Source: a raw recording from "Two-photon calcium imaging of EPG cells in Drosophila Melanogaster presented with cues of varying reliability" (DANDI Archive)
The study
The authors image EPG neurons, the head-direction (compass) cells of the Drosophila central complex, in head-fixed flies walking on an air-supported ball. They ask how the reliability of visual and wind cues shapes the head-direction signal, and how cues are combined and learned.

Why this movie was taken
It is one of many recordings in the collection, not chosen for what it shows. An adult female (fly 62, 60D05/GCaMP7f) sees a bright stripe rotating in open loop, independent of her turns; its speed, direction and position are not in the file. The protocerebral bridge runs across the frame; each half maps the full circle of directions. GCaMP7f brightens with calcium. Top: fluorescence. Bottom: rise above each pixel's 20th percentile in this clip, more smoothed; leftover brain movement also shows there. The clip covers 0 to 29.88 s in 138 frames (about 0.22 s each), each averaging 2 volumes and all 12 planes, so depth is lost. Rigid in-plane motion correction; fixed contrast; no bleaching correction stated; scale not recorded; the view may be mirrored. On the ball, the fly turned about 108 degrees in the first 3 s, barely turned from about 3 to 12 s, then turned again in both directions.

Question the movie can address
How is EPG activity distributed along the bridge, and does it change over time while the stripe rotates and the fly turns or stays still?

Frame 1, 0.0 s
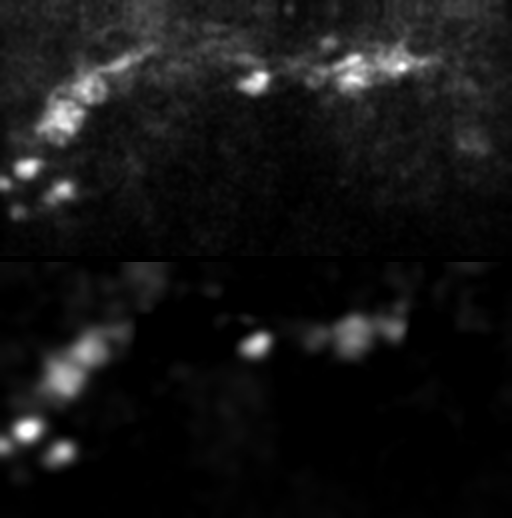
EPG neurons are the fly's compass. Each sends dendrites into a wedge of the ellipsoid body and an axon to a glomerulus of the protocerebral bridge, filmed here. In other work, recurrent excitation and broad inhibition hold their activity to one bump, copied into each half of the bridge. Turning signals shift the bump, while visual inputs tie it to landmarks through plastic synapses. Because this stripe rotates regardless of her turns, self-motion and visual cues can disagree, so the recording can show whether the bump moves, and whether it does so while she is still.

EPG activity is already concentrated in two stretches of the bridge. In one half, calcium is high in two neighbouring glomeruli toward the lateral end, with weaker signal just medial to them; in the other, it is high in glomeruli nearer the middle. Both stretches also exceed their own low baseline, so this is not just uneven expression. Lateral in one half and more medial in the other fits the shifted repeat of the direction map, so both probably signal one heading. The compact bright spots beyond the lateral end and beneath the midline are probably EPG cell bodies, though one frame cannot show whether their brightness reflects calcium. Nor can it show movement or which direction is encoded.

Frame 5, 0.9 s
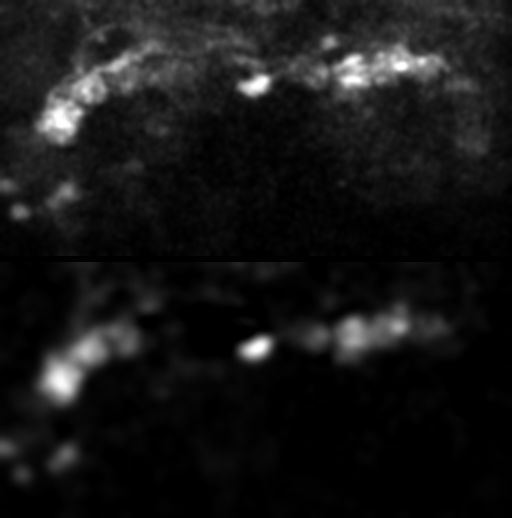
The EPG network holds its bump almost in place: the same two lateral glomeruli in one half and the same stretch in the other stay active. Which of the lateral pair is stronger alternates between frames, so that is not a steady shift. At the edges, calcium rises modestly in the glomerulus medial to the pair from about 0.4 s, and by 0.9 s it reaches weakly further lateral in the opposite half. Because the direction map repeats across the bridge, medial in one half and lateral in the other are probably the same direction, so the bump may be widening or starting to move that way as the fly turns. Her turn, about 42 degrees in the first second, and the stripe cannot be separated here.

A bright probable cell body beyond the lateral end vanishes within 0.2 s and its neighbour dims sharply. GCaMP7f would not normally decay that completely so fast, so brain movement in depth is likelier, and that first brightness says little about calcium.

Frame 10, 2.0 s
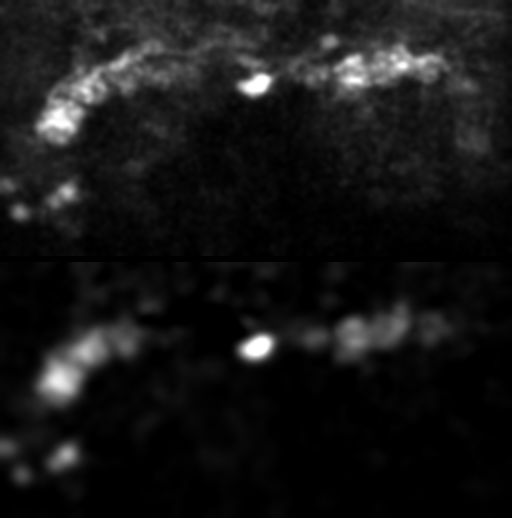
The EPG bump stays near its starting position, so the slight spread at 0.9 s has not become a lasting movement. Around 1.3 to 1.5 s, calcium falls sharply in the inner glomerulus of the lateral pair while the outermost stays high. In the other half the main stretch weakens and activity is left relatively stronger toward the midline. By 2.0 s the inner glomerulus has largely recovered, and the other half regains its earlier pattern at somewhat lower calcium.

Lateral in one half and medial in the other fit the same direction on the repeated map, so the bump probably tilted that way briefly and returned. Brain movement in depth can also dim parts of the bridge this fast, but would not so easily give matching changes in both halves.

In other work one glomerulus corresponds to about 45 degrees (PMC5440168). She has already turned about 77 degrees by 2 s, which alone should have carried the bump between one and two glomeruli. It has gone nowhere on balance, so the compass is not simply following her turn, and the stripe may be opposing that drive.

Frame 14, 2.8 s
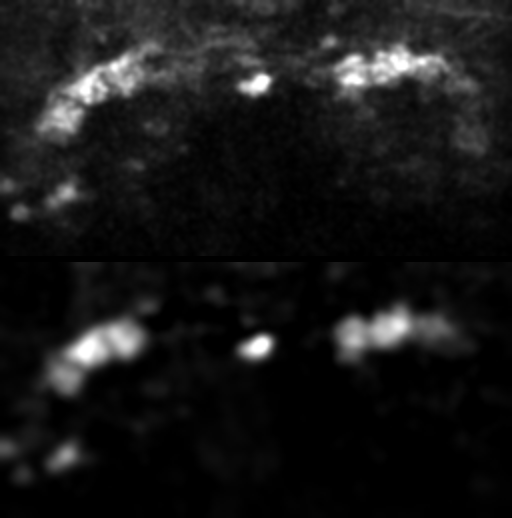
The EPG bump now moves along the bridge by about one glomerulus, starting around 2.2 s. In one half, the outermost glomerulus gives up the lead to its inner neighbour by 2.2 to 2.4 s, and the next glomerulus medially then rises through 2.8 s. The other half follows: weak activity toward the midline disappears by 2.4 s, the main stretch strengthens, and calcium spreads faintly lateral by 2.8 s. Leading glomeruli gain as trailing ones fade, in matching map directions, which brain movement would not easily mimic. The outermost glomerulus's small rebound at 2.8 s means the bump is still broad.

Probably asymmetric excitation recruits EPG cells ahead of the bump while inhibition quiets those behind. In other work, P-EN neurons supply this push during turns (PMC5440168); here the rotating stripe could contribute too. The timing fits self-motion poorly. Her first 77 degrees of turning, up to 2 s, left the bump where it was, while this step of roughly 45 degrees comes as she adds only about 31 degrees in the same direction. GCaMP lag of a few tenths of a second would not explain so long a delay.

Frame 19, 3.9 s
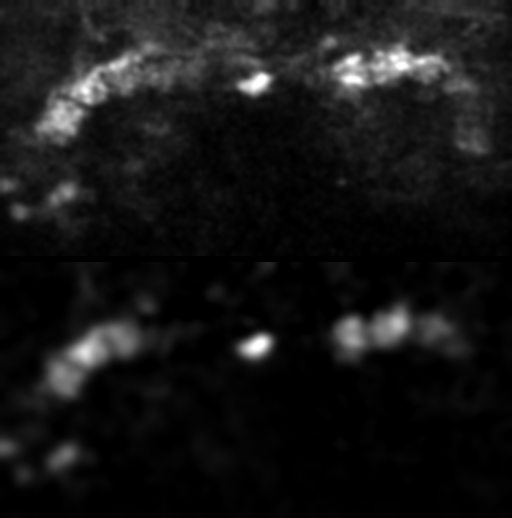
The EPG bump finishes its advance and then slips partly back as the fly stops turning. At 3.1 s it reaches its furthest point: the medial glomerulus of the active trio nearly matches the central one, and calcium also rises on the lateral side of the opposite half. From 3.3 to 3.7 s both leading edges dim, while the outermost glomerulus recovers slightly and the opposite half shifts its balance toward the midline. These are matching map directions, so the retreat, less than one glomerulus, is probably real.

The central glomerulus still leads but weakens by 3.9 s. In other work, EPG activity often falls when flies turn less, so lost self-motion drive may explain both the stalled advance and the lower calcium. The backward slip needs something more, perhaps the stripe pulling through visual synapses or the ring relaxing. Slow GCaMP decay blurs its timing.

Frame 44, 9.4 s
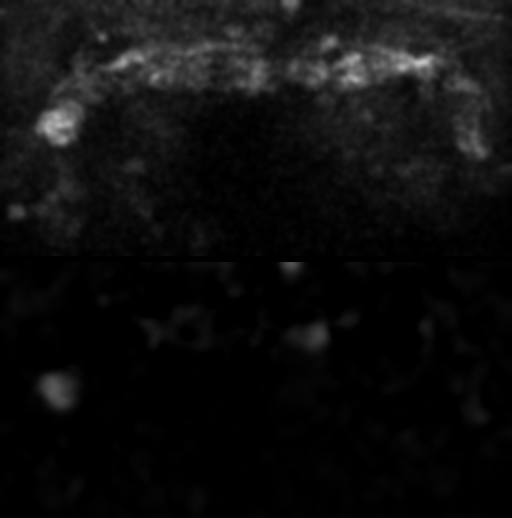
The EPG network shifts its activity around the compass while the fly barely turns, so self-motion is unlikely to be the main drive. Between about 4.5 and 5.0 s the bump leaves the inner lateral glomeruli, and the outermost glomerulus leads again, with glomeruli next to the midline rising opposite. By 5.5 s calcium is weaker overall and split, with fainter signal also in mid-half glomeruli and the opposite lateral arm. That second set takes over by 5.9 s and peaks near 6.5 s, fades through 8.3 s, and the first set returns by 8.9 s, persisting weakly at 9.4 s.

The paired changes fit one bump relocating about half a circle and later returning. The coexisting peaks at 5.5 s suggest a jump, with one peak suppressing the other through shared inhibition, though GCaMP decay could mimic overlap. The outermost glomerulus has now stood out near 1.5, 5.2 and 9.0 s, almost evenly spaced, the last two without her turning. The rotating stripe, coming round again, would produce such a repeat through its visual synapses; internal drift would be less regular.

Lower calcium fits immobility, but cell bodies and surrounding tissue also change appearance from about 4.3 s, so depth movement probably contributes to that drop.

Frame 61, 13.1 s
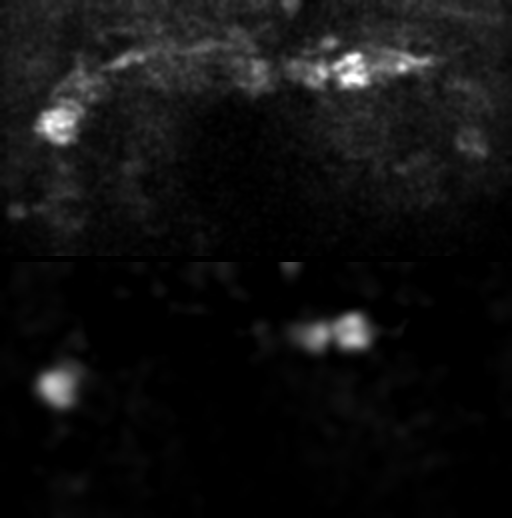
The EPG bump makes a small excursion while the fly is nearly still, then strengthens sharply. By 10.0 s calcium leaves the outermost glomerulus for its inner neighbour, while in the opposite half it moves one to two glomeruli laterally. These are matching map directions. The bump stays there, weak, through 11.3 s, then returns by 12.4 s. This again brings the outermost glomerulus to the fore, near 12.7 s, after 1.5, 5.2 and 9.0 s: four times at intervals of about 3.8 s, mostly without turning. A regular beat in a still fly points to the stripe, probably passing the same place once per lap, rather than internal drift. The bump goes out and comes back instead of following a full circle, so the stripe may capture it for only part of each lap.

By 13.1 s the outermost glomerulus and two neighbouring glomeruli in the opposite half carry much more calcium, while mid-half glomeruli and the opposite lateral arm are dimmer than at 9.4 s. She has turned only about 9 degrees in that last second, so renewed turning is at best part of the cause. Arousal or the stripe could also strengthen the bump, and a stronger bump would recruit more inhibition elsewhere. A sudden dimming of most of the bridge at 12.4 s suggests depth movement as well.

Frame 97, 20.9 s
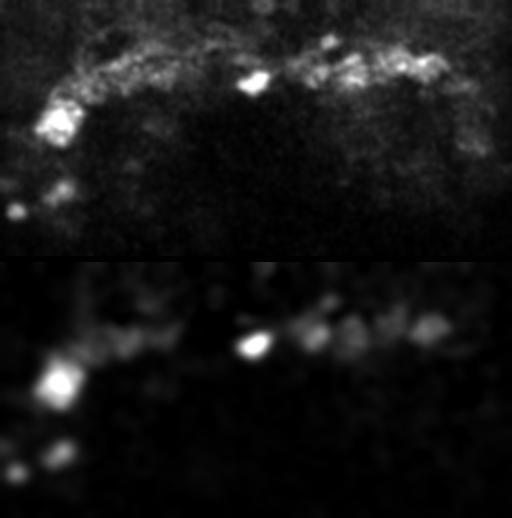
The EPG bump makes two successive excursions from its 13.1 s heading and comes back each time. In the first, from about 13.7 to 15.5 s, the inner neighbour of the outermost glomerulus leads, with strong activity one glomerulus further lateral in the opposite half, while her heading stays within about 10 degrees. By 15.9 s the outermost glomerulus leads again, together with glomeruli near the midline and, weakly, the tip of the opposite lateral arm, as expected where the map wraps round. In the second, by 17.4 to 18.5 s, the inner neighbour leads and the next one medially fills in, while activity in the opposite half spreads laterally: one to two glomeruli in matching map directions. By 19.4 s the bump is broad and weaker. By 20.1 s the outermost glomerulus dominates again, without an obvious stepwise retreat.

The outermost glomerulus peaks near 16.8 and 20.5 s, keeping the interval of about 3.8 s seen while she was still. Her slow turn one way until 18 s and faster turn back did not reset it, so the stripe is the likelier pacemaker, with turning perhaps changing how far the bump goes. The broad stage probably reflects old and new positions competing before inhibition selects one, blurred by GCaMP decay.

A compact near-midline spot reappears near 15.5 s and is very bright by 20.9 s. It stays lit throughout the second excursion and the probable cell bodies return too, so it is probably a soma brought back into view by depth movement.

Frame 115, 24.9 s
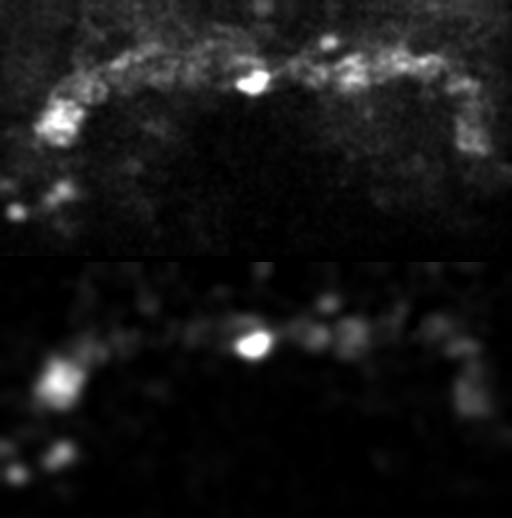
The EPG bump leaves its heading, relocates to a distant one and returns. By 21.6 s two pairs of peaks coexist: the original bump, shifted one glomerulus (inner neighbour, plus mid-half glomeruli opposite), and a second one near the midline, matched by the opposite lateral arm. The first fades through 22.2 s, and by 22.9 s the second stands almost alone. This looks like a jump, with shared inhibition silencing the older peak; slow GCaMP decay may prolong the overlap. Paired changes in both halves argue against depth movement as the whole cause. Allowing for the map's wraparound, the second site lies roughly three to four glomeruli from the first, approaching the opposite side of the compass.

From 23.6 s the outermost glomerulus recovers, joined by a near-midline glomerulus opposite at 24.2 s. This return arrives about 3.8 s after the last one, so the stripe probably sets its timing. She is meanwhile turning fast, about 100 degrees one way from 22 to 25 s, without disturbing that interval; her turns may instead explain why the bump goes so much further out than before. By 24.9 s activity is broader, and the opposite arm remains partly active.

The bright midline spot persists throughout, so it is unlikely to report the bump and is probably a soma.

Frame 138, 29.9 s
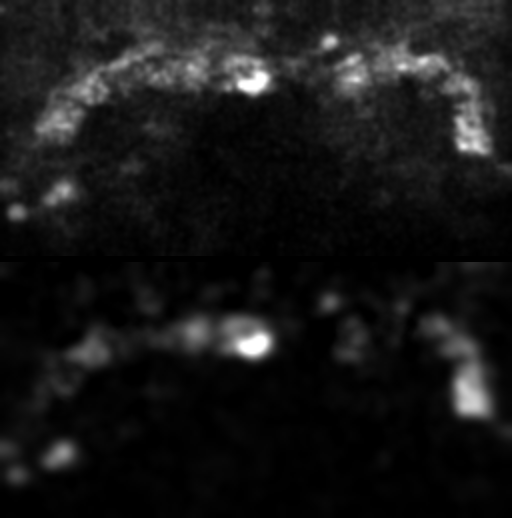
The EPG bump makes two similar departures from its usual heading, with a reset between them. From 25.1 s calcium passes from the outermost glomerulus to its inner neighbour. From 25.5 to 26.2 s the second site seen at 22.9 s rises again alongside it: glomeruli near the midline, matched by the opposite lateral arm, though less strongly than before. From 26.4 to 27.0 s that site fades, and activity instead fills the glomeruli medial to the inner neighbour and, opposite, those at the bend into the lateral arm. By 27.5 s the outermost glomerulus leads again, and by 28.1 s the original bump is narrow and strong. The order of sites is not that of a smooth lap. It looks more like competition between peaks, in which shared inhibition probably removes the loser, with GCaMP decay prolonging the overlap.

The bump steps the same way by 29.0 s, then from 29.2 s relocates to near-midline glomeruli and the opposite lateral arm, which dominate by 29.9 s. Faint activity at the old site fits a jump.

The reset near 28.1 s again falls about 3.8 s after the previous one, as it has through turning and stillness alike. The stripe therefore probably times these moves, while her turns could still affect how far the bump goes.

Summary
EPG compass neurons hold heading as a bump of activity, copied into both bridge halves. In other work, recurrent excitation and shared inhibition maintain it, turning signals push it and visual inputs anchor it. Here, GCaMP7f reported a bump at the lateral end of one half and nearer the middle of the other. It did not shift lastingly while the fly turned 77 degrees in 2 s, then advanced about one glomerulus by 3.1 s. From then on a cycle stood out: about every 3.8 s (near 1.5, 5.2, 9.0, 12.7, 16.8, 20.5, 24.2 and 28.1 s) the outermost glomerulus and its near-midline partners opposite took the lead, then activity moved away and returned. Early excursions reached the inner neighbours, or half a circle away near 6.5 s; later ones also reached near-midline glomeruli and the opposite lateral arm (22.9, 29.9 s). Calcium was lowest from about 5 to 12 s.

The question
Largely answered. EPG activity is concentrated in one stretch per bridge half, lateral in one and more medial in the other, as expected from one heading on a repeated map, though two peaks sometimes coexist. Its position changes whether she turns or not. The cycle of 3.8 s (spread about 0.2 s) runs through near-stillness from 3 to 12 s and through turns in both directions, so her turning does not set it. The rotating stripe is the likely pacemaker: a second fly in the same open-loop condition, turning differently, shows the same period, other open-loop recordings show different ones, and none is evident in a closed-loop clip that passes into darkness. One lap per cycle would mean about 95 degrees per second. Stripe position was not logged, so this remains an inference. Lower calcium during stillness fits lost turning drive, but depth movement probably contributes.

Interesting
1. The bump visits one heading once per cycle but does not run smooth laps: it steps out, then jumps or falls back. In other work visual ring neurons inhibit EPG cells through plastic synapses (PMC9729112), so a fast stripe may hold the bump for only part of its path. The rhythm is clear, the reason for the incomplete laps is uncertain. Test with logged stripe position, several speeds and darkness.

2. Two distant peaks coexist near 5.5, 21.6 and 25.8 s before one dominates. This suggests jumps resolved by competition. Confidence is moderate, because GCaMP decay could create overlap. Test with faster imaging of the ellipsoid body, and by silencing Delta7 or ring neurons, both proposed sources of the shared inhibition (PMC10353971).

3. The midline spot, probably a soma, fades from about 4.5 s, is nearly absent by 6.5 s and returns near 15.5 s. Other probable cell bodies and the surrounding tissue change over much the same period, and this outlasts the bump's recovery by 13.1 s, so slow depth movement is likelier than cell silence. That movement does not share the 3.8 s rhythm, so it does not explain the bump's cycle. Test with a calcium-independent fluorophore and separate imaging planes.

